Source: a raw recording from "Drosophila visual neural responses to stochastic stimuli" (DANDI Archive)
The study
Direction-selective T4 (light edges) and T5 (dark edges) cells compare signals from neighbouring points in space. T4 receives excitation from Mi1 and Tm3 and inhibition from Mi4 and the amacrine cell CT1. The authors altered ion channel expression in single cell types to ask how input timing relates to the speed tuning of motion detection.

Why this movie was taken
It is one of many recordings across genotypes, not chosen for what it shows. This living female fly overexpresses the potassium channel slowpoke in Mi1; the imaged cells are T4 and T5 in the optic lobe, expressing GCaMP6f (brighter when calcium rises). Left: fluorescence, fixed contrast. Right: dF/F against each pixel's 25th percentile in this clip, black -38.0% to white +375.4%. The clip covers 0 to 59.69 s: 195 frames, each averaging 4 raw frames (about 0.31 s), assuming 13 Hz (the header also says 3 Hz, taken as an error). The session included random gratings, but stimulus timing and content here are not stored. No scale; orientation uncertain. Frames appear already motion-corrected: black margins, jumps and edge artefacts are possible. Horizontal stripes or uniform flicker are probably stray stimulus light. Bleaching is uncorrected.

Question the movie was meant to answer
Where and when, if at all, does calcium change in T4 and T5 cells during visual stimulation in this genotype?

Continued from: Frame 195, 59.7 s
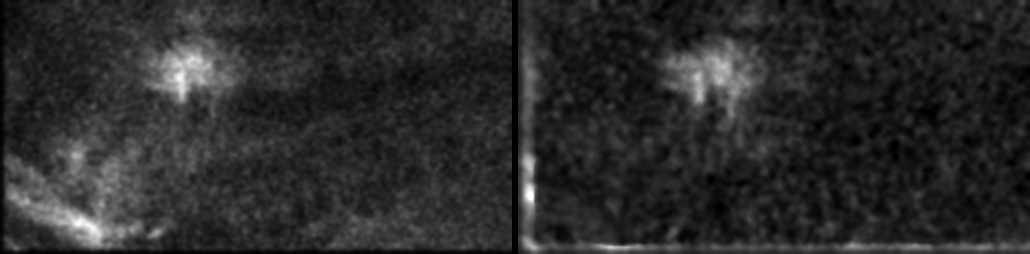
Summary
T4 and T5 cells detect motion by comparing signals from neighbouring points in space, and send axons to direction-specific lobula plate layers. Here GCaMP6f reports calcium in their neurites while Mi1, an excitatory input to T4, carries extra slowpoke, which probably shortens Mi1 depolarisation. Activity was local and intermittent. A compact cluster active at 0.0 s was quiet by 0.6 s, and little but one marginal spot stayed clearly active until about 9 s. Broad recruitment followed, and a calcium peak then passed between neighbouring processes along a strip, away from the margin band, at 12.3–14.2 s and again at 24.3–26.5 s. The opposite order, toward the margin band, ran along a parallel band bordering the dark gap at 32.6–35.1 s and 44.9–47.4 s. The four passages kept a nearly equal, even pace, taking about 2 s each, and each place stayed high for about 0.9–1 s. Across the dark gap, separate groups held calcium for seconds: an upper cluster (mainly 17–27 s), a side group (36–41 s) and an upper-edge group (55–58 s). After a lull from about 49 to 54 s and this weak upper-edge rise, the upper cluster's site became active again at 58.8–59.7 s. Tissue movement contributed around 12, 33 and 35 s but does not explain the passages.

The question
The movie answers this largely. It shows where and when calcium changes: along the strip (12.3–14.2 and 24.3–26.5 s), along the band (32.6–35.1 and 44.9–47.4 s) and in several groups across the gap, with quiet periods between. The passages are the best evidence for sequential activity, because the peak moves linearly over many frames, after correction for tissue shift, while the margin band stays nearly in place. The bright spot at the lower border at 45.8 s is less secure, as an edge artefact could produce it. Stimulus timing is not stored, but two flies labelled as controls and a second Mi1-slowpoke fly were most active at nearly the same times (about 12–13, 24–25, 34–35 and 46–47 s). This shared timing makes visual drive very likely, assuming the recordings started at the same point of one stimulus sequence. T4 cannot be separated from T5. The occurrence and rough timing of responses are not obviously changed by slowpoke, but its effect on speed tuning cannot be judged without stimulus speeds and matched imaging planes.

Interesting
1. The strip and band are parallel, lie side by side with little overlap along most of their length, and carried calcium in opposite directions, twice each. While one responded strongly, the other responded only weakly. They are probably adjacent lobula plate layers with opposite preferred directions, an arrangement known from other work (PMC7069908). I am confident of the orders and the separation, and moderately sure of the layers. Present gratings in known directions and map the layers with a structural marker.

2. Groups across the dark gap followed slower time courses than the strip and band, but the upper cluster's site or the tissue above it also rose at 12.0, 24.0, 34.8–35.1 and 47.1–47.4 s, when each passage was at the margin-band end. These cells may therefore view the same part of the visual field, with the slow parts coming from sustained or repeated input. Confidence is moderate for the timing and low for the cause. Record volumetrically in darkness and during gratings of several speeds, with Mi1-slowpoke and control flies.

3. The margin band stayed bright with modest dF/F and lost about a fifth of its fluorescence over the minute, from bleaching or a slow focus change. It may be a dense neurite bundle with high resting GCaMP6f, although steady calcium would be hidden by this baseline. I am fairly sure of its low modulation, but not its cause. Co-express a calcium-insensitive red protein and compare the ratio across regions.

